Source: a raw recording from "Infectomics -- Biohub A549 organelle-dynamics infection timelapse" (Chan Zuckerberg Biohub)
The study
Live A549 human lung adenocarcinoma cells carrying a fluorescent organelle reporter were imaged in 3D over time on Mantis, a label-free and light-sheet microscope, as uninfected controls or after Dengue or Zika virus infection (MOI 5), to record organelle dynamics during infection.

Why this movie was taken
It is one field of an uninfected control (no virus or vehicle), well B1, one of 12 control fields in wells B1 and B4. Top panel: fluorescence, green = SEC61B (endoplasmic reticulum). A viral sensor (magenta) is listed, but this well shows only background there, so its cells appear to lack it. Bottom panel: label-free phase of the same field, one plane. 0.170 µm per pixel in the original description; 50 frames, 30 min apart, from 4 h to 28.5 h after the other wells were infected (taking the archive's 'hours post perturbation' as the first frame). Fluorescence is a projection that may not span the whole cell depth, shown with gamma 0.7 and fixed contrast; the brightest parts can saturate. Bleaching, drift and focus are uncorrected. Fields of one well may overlap. The field was not chosen for any event and may be uneventful.

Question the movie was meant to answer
Without virus, how do the endoplasmic reticulum signal, cell shape and cell number behave over about a day, as a baseline for the infected wells?

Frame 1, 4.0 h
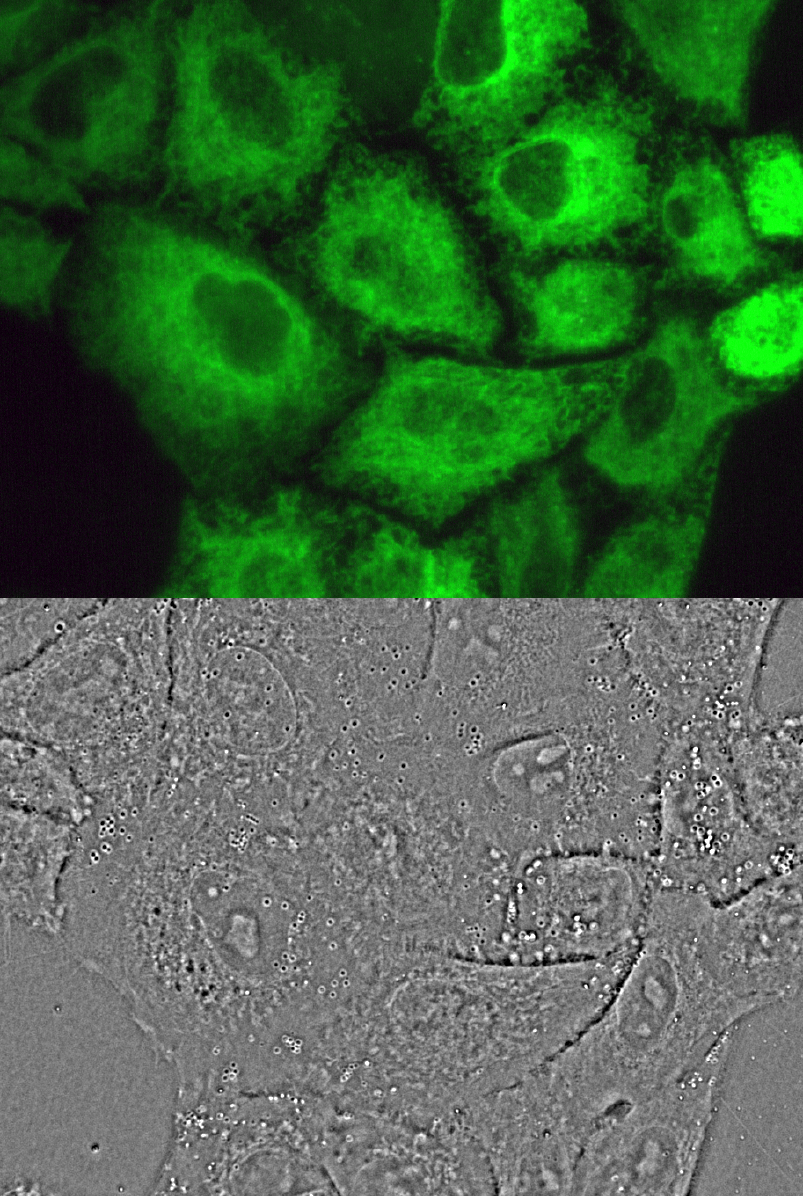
These A549 cells are epithelial-like lung carcinoma cells that spread, crawl, and divide about once a day in culture. SEC61B belongs to the translocon, the channel through which new secretory and membrane proteins enter the endoplasmic reticulum (ER), so the reporter marks ER membrane, including the outer nuclear envelope continuous with it. Dengue and Zika viruses build their replication sites from this membrane; this virus-free field asks how much the ER, cell shape and cell number change through ordinary growth, migration and division.

At the start, the cells form a nearly continuous sheet, mostly well spread and interphase-looking, with open substrate still available on two sides. Their ER is organised as expected: SEC61B rims many nuclei, is densest beside them, and thins into a lacy network of tubules toward the cell margins. Phase shows prominent nucleoli in most nuclei, consistent with active ribosome production, and many refractile granules, probably lipid droplets or other vesicles. The elongated cell below the centre differs: its nucleus is granular without distinct nucleoli, so it may be in late G2 or prophase. Reporter level varies severalfold between neighbours, probably from unequal expression and cell thickness. Two compact cells at the right edge are brightest; they may be thicker, high expressers or starting to round up, and one frame cannot separate these.

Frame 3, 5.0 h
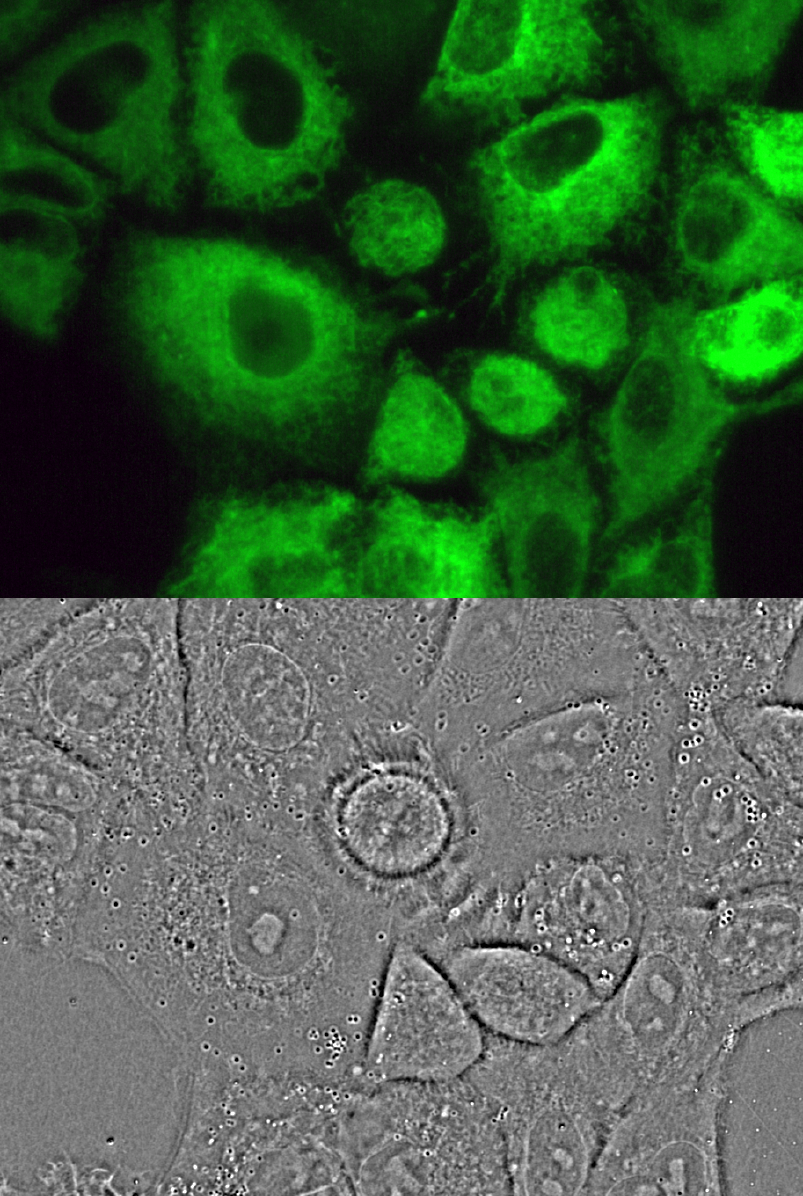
Two neighbouring cells enter mitosis half an hour apart. The elongated cell below the centre was spread at 4.0 h, a sphere at 4.5 h, and is now two compact daughters pressed together and already flattening, so cell number rises by one. The central cell stayed spread until 4.5 h, then rounded up. Radial streaks around it in phase are probably retraction fibres that keep it anchored and guide respreading. Rounding typically comes from adhesion disassembly and cortical actomyosin tension plus osmotic pressure, making room for the spindle.

The ER follows: its lacy periphery collapses into the sphere and the dark nuclear area disappears, consistent with nuclear envelope breakdown. The daughters' nuclei are still poorly resolved, so reassembly may be incomplete.

This speed, from spread to divided within an hour, fits a first divider that was already in late G2 or prophase at 4.0 h. The lower bright right-edge cell has spread and shows a nucleus, which argues against mitotic entry.

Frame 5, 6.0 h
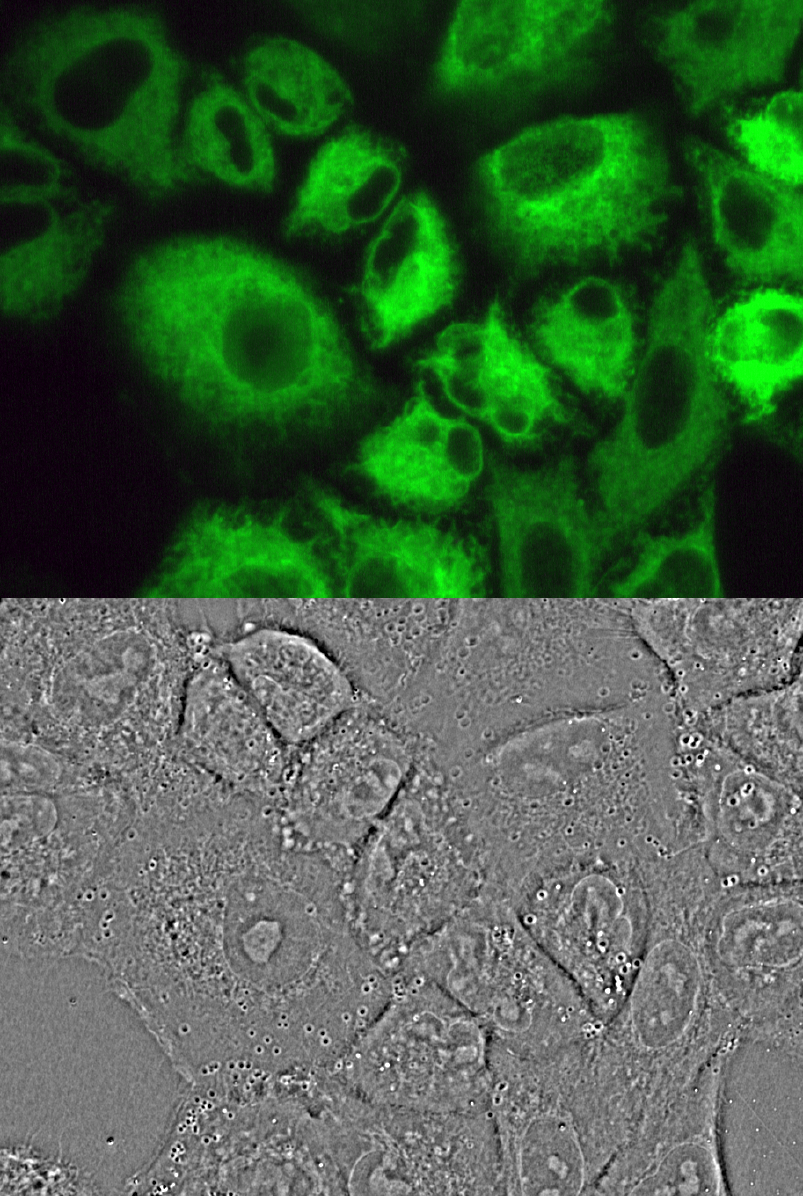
Two more cells complete division, adding two cells. The central sphere has become two daughters by 5.5 h. The spread cell to its upper left still had an intact nucleus at 5.0 h, was round at 5.5 h and is two compact cells now, so envelope breakdown through cleavage took under an hour. Its sphere briefly held intense SEC61B foci, perhaps clustered ER membrane, beside a dark area that probably excluded ER around chromosomes or spindle.

The daughters rebuild their nuclei as ER membrane wraps the chromatin: SEC61B outlines small dark nuclei in the central pair, lying on the sides facing each other, with most ER behind them. Probably the ER remains gathered around the centrosomes on the far sides. Beads along the central pair's margins in phase may be blebs.

The first pair flattens further, but SEC61B rims several unequal compartments in each cell. They could be strongly lobed nuclei, micronuclei from chromosome missegregation, or vacuoles; without a DNA marker these remain unresolved. Even virus-free cells thus remodel their ER drastically.

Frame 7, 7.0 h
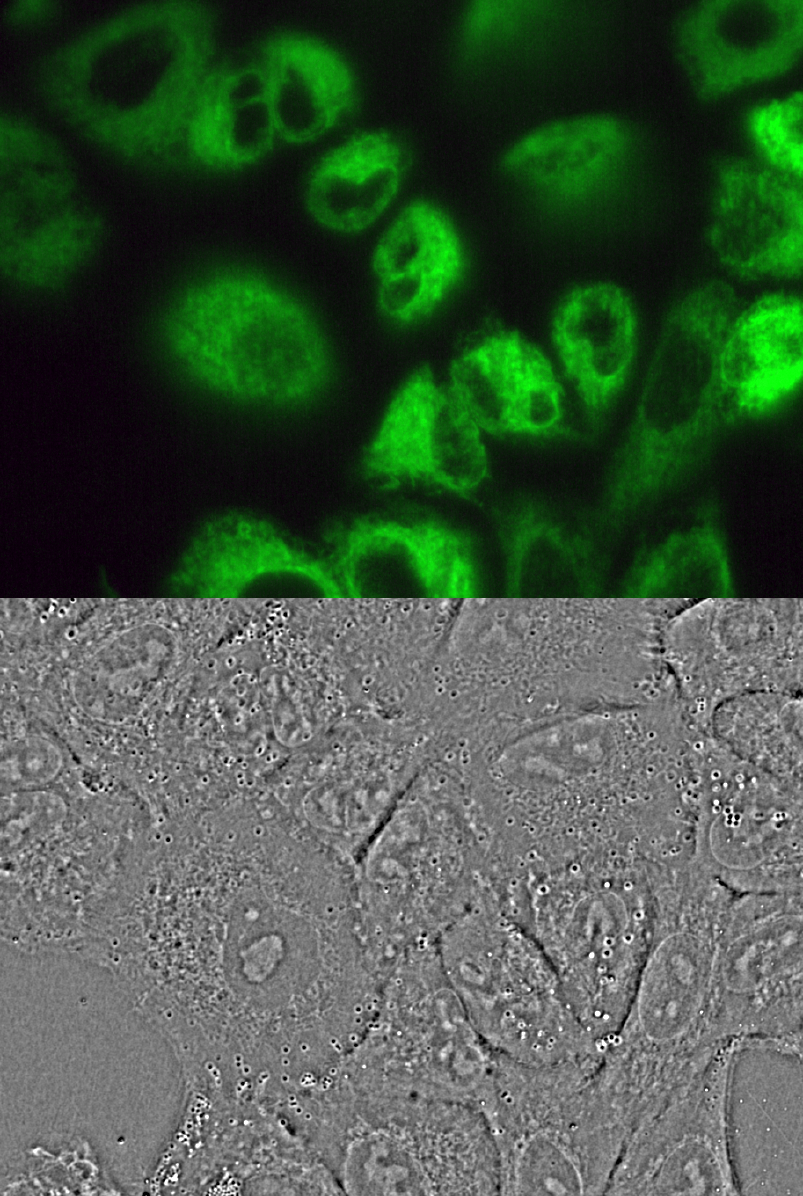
The six daughters of the three recent divisions settle into early G1: no further cell rounds up, and cell number holds. In phase the dark clefts around the upper-left pair fade as these daughters flatten and respread, probably by rebuilding adhesions and relaxing cortical tension. Nucleolus-like bodies are visible in several daughter nuclei, consistent with ribosomal RNA synthesis restarting.

SEC61B now rims larger nuclei, as expected when import and envelope growth expand them. Many are indented or subdivided. In the first pair, the lower daughter's two compartments adjoin at 6.5 h and look like one nucleus at 7.0 h, favouring a lobed nucleus crossed at different heights. Its sister keeps a separate round compartment, so a micronucleus or vacuole remains possible there.

The apparent shrinkage of the large spread cells' ER is not retraction: phase shows them equally spread, and other control fields of this well lose their peripheral signal at the same moment, so the fluorescence probably sampled a higher level, losing the thin periphery. The 7.0 h dimming is therefore a poor baseline for ER amount.

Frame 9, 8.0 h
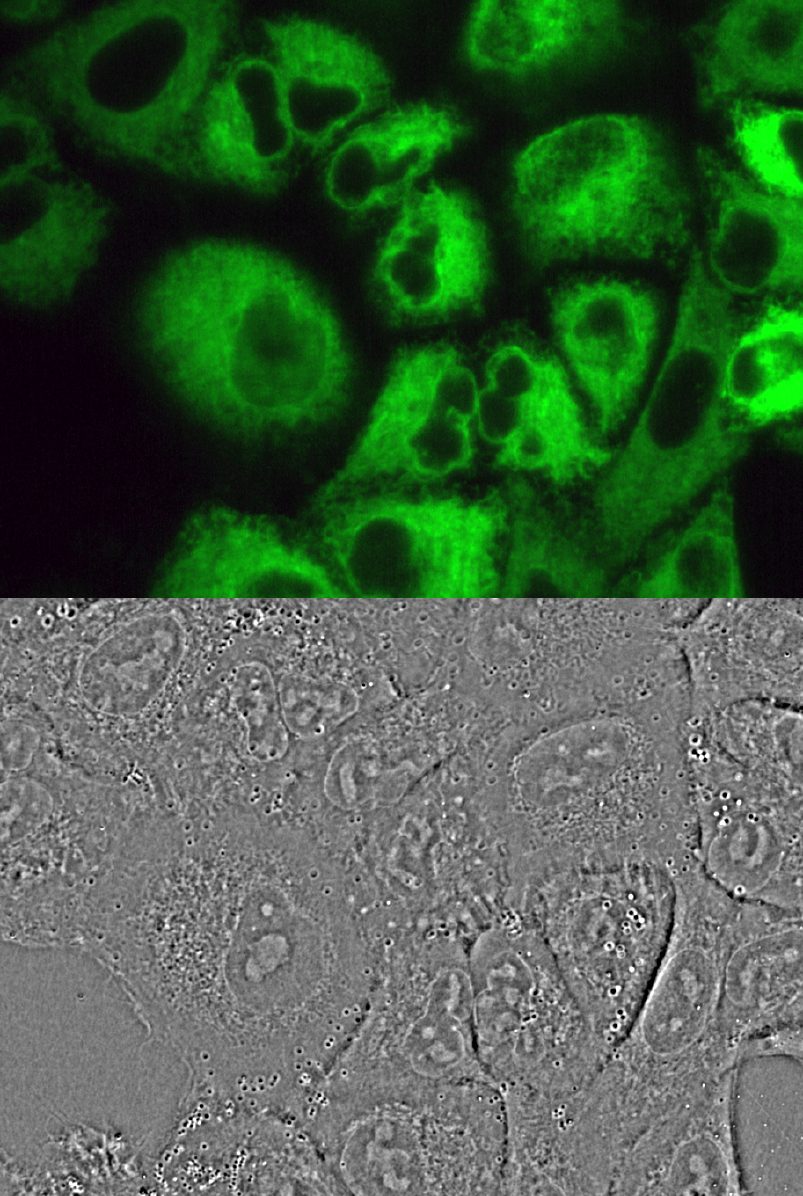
The six daughters of the three divisions continue their early-G1 rebuilding: they flatten and spread, while their nuclei become clearer and several look larger. No cell rounds up, so cell number holds. The two compartments in the left daughter of the upper-left pair appear as one pinched nucleus at 8.0 h, and both lower daughters have multilobed nuclei. This strengthens the lobed-nucleus reading, perhaps from uneven envelope closure around chromatin or cytoskeletal forces at the indentation. One lower daughter keeps a smaller, separate SEC61B-rimmed compartment, still either a micronucleus, another nuclear lobe or a vacuole.

In the upper-left and lower pairs, the nuclei still lie toward the sister and most ER lies behind them, so division polarity outlasts cytokinesis by at least two hours.

The large spread cells regain nuclear rims and peripheral ER with little change in phase, supporting a shift in sampled height rather than ER growth.

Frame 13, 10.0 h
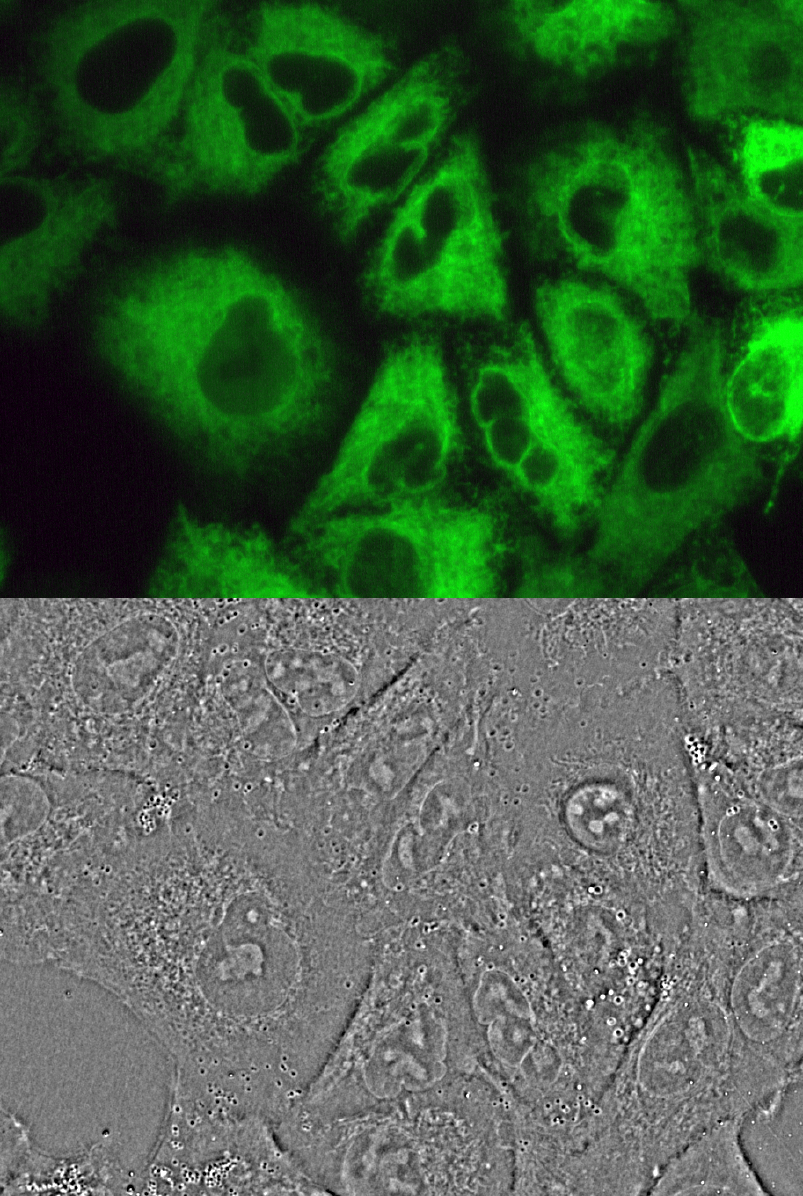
No cell divides, but the spread cell right of the central pair contracts its nucleus within about an hour. In phase the nucleus is a long oval of about 20 µm at 8.0 and 8.5 h, shortens to about 15 µm by 9.0 h, and is round and about 12 µm across by 9.5 h, where it stays at 10.0 h while ER presses into one side. Its boundary sharpens and its nucleoli become compact, bright bodies. Persistent nucleoli, a SEC61B-poor nucleus and a still-spread cell argue against ordinary mitotic entry. The nucleus may be rounding upward as cytoskeletal compression relaxes, or losing volume through stress or early death; without blebbing or detachment, death is not established.

Meanwhile the six daughters spread and elongate further, and a gap opens between the lower sisters. The left lower nucleus is broader and less visibly divided, consistent with continuing G1 envelope remodelling. The right sister's extra compartment now abuts its lobed nucleus and resembles it in phase, favouring a lobe or micronucleus over a vacuole. Thus even uninfected cells can show marked nuclear deformation.

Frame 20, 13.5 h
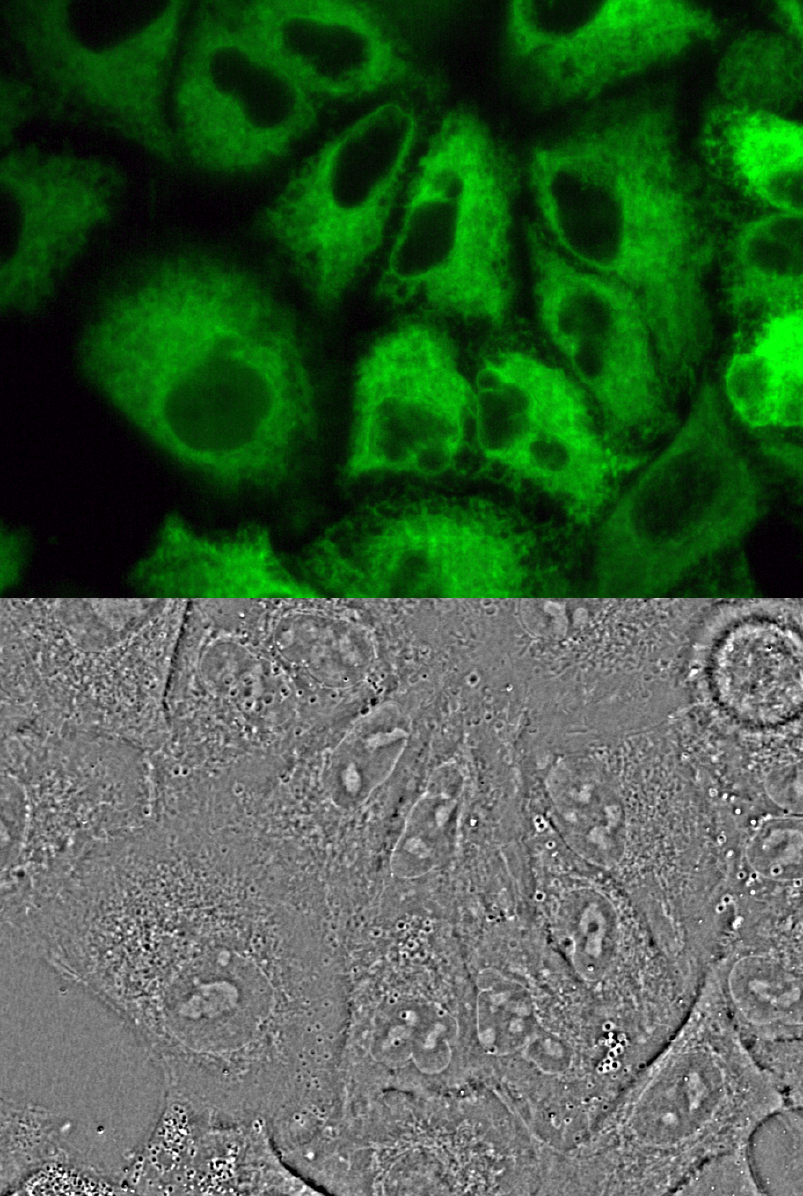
The cell with the contracted nucleus recovers: the nucleus lengthens into an oval at 10.5 h, is a broad oval about 20 µm long by 11.0 h, and stays broad, with distinct nucleoli. This reversal argues against early death and favours transient rounding or volume loss, perhaps from altered cytoskeletal tension or osmotic balance; the cause remains unknown.

At the upper right, a dim reporter cell that was still spread at 13.0 h is a sphere at 13.5 h, with no nuclear outline in phase. Mitotic entry is likely, the first since the early divisions, but detachment in death is not excluded. Cell number has not yet changed.

The six daughters continue interphase without another division. The left central daughter's nucleus smooths into one oval, while its sister's keeps a SEC61B-lined fold, so envelope remodelling proceeds unequally even between sisters. The left lower daughter retracts its trailing corner and closes much of the gap to its sister. The sister's smaller compartment still contains a nucleolus-like body, further disfavouring a vacuole.

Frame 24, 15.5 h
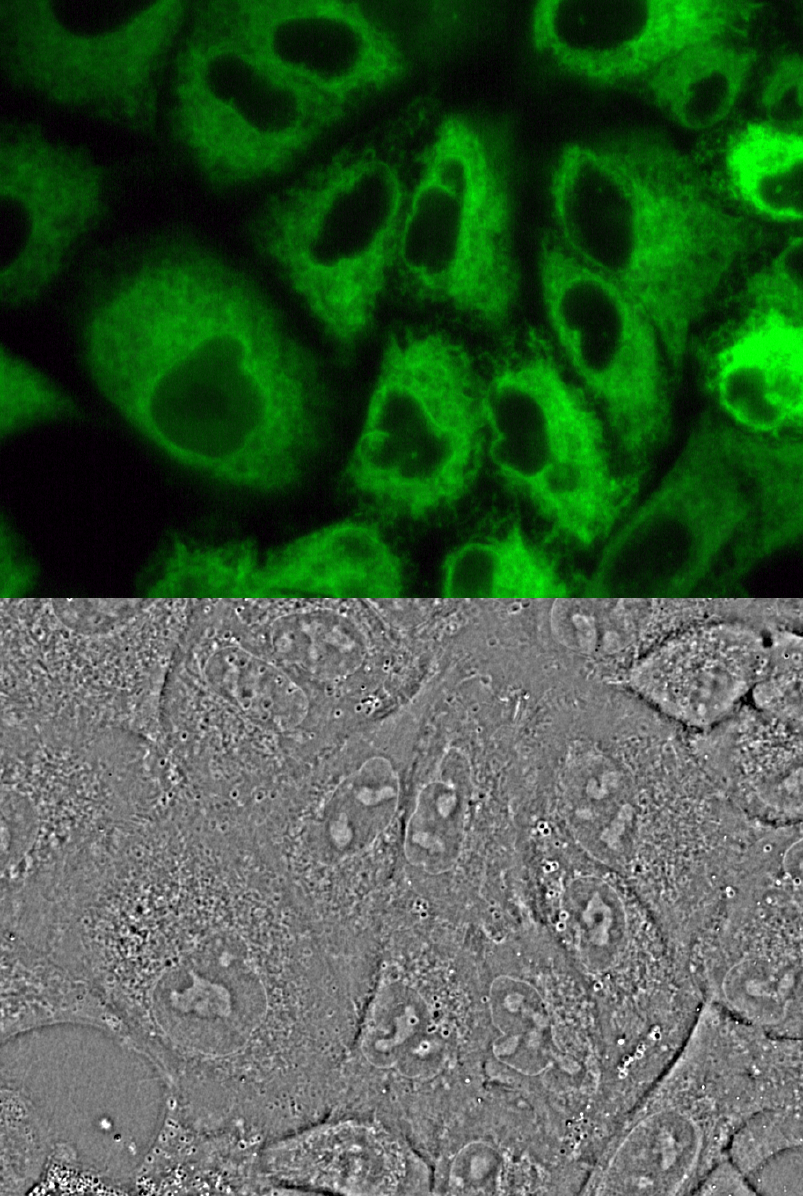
A second wave of division adds two cells, five divisions in all so far. The upper-right sphere has split into two heavily blebbing daughters by 14.0 h, and both rebuild nuclei afterwards, ruling out death; one lies partly outside the field. The large bottom cell follows half an hour later at the same pace: still spread at 13.5 h, it is a sphere anchored by probable retraction fibres at 14.0 h and two daughters by 14.5 h. Each cell thus goes from spread to divided within about an hour.

At 14.0 h, SEC61B in the bottom sphere forms curved, sheet-like profiles and a dense focus without a closed nuclear rim, consistent with mitotic ER after envelope breakdown. One daughter has a SEC61B-rimmed nucleus by 14.5 h, and both do by 15.0 h. By 15.5 h they have flattened and nucleolus-like bodies are visible, so the nucleus rebuilds within about an hour of cleavage.

The right lower daughter's extra compartment loses SEC61B contrast but keeps its outline, so a lobe joined at another height and a micronucleus both remain possible. At the left edge, a neighbour extends into the open substrate, probably by lamellipodial migration, narrowing the gap.

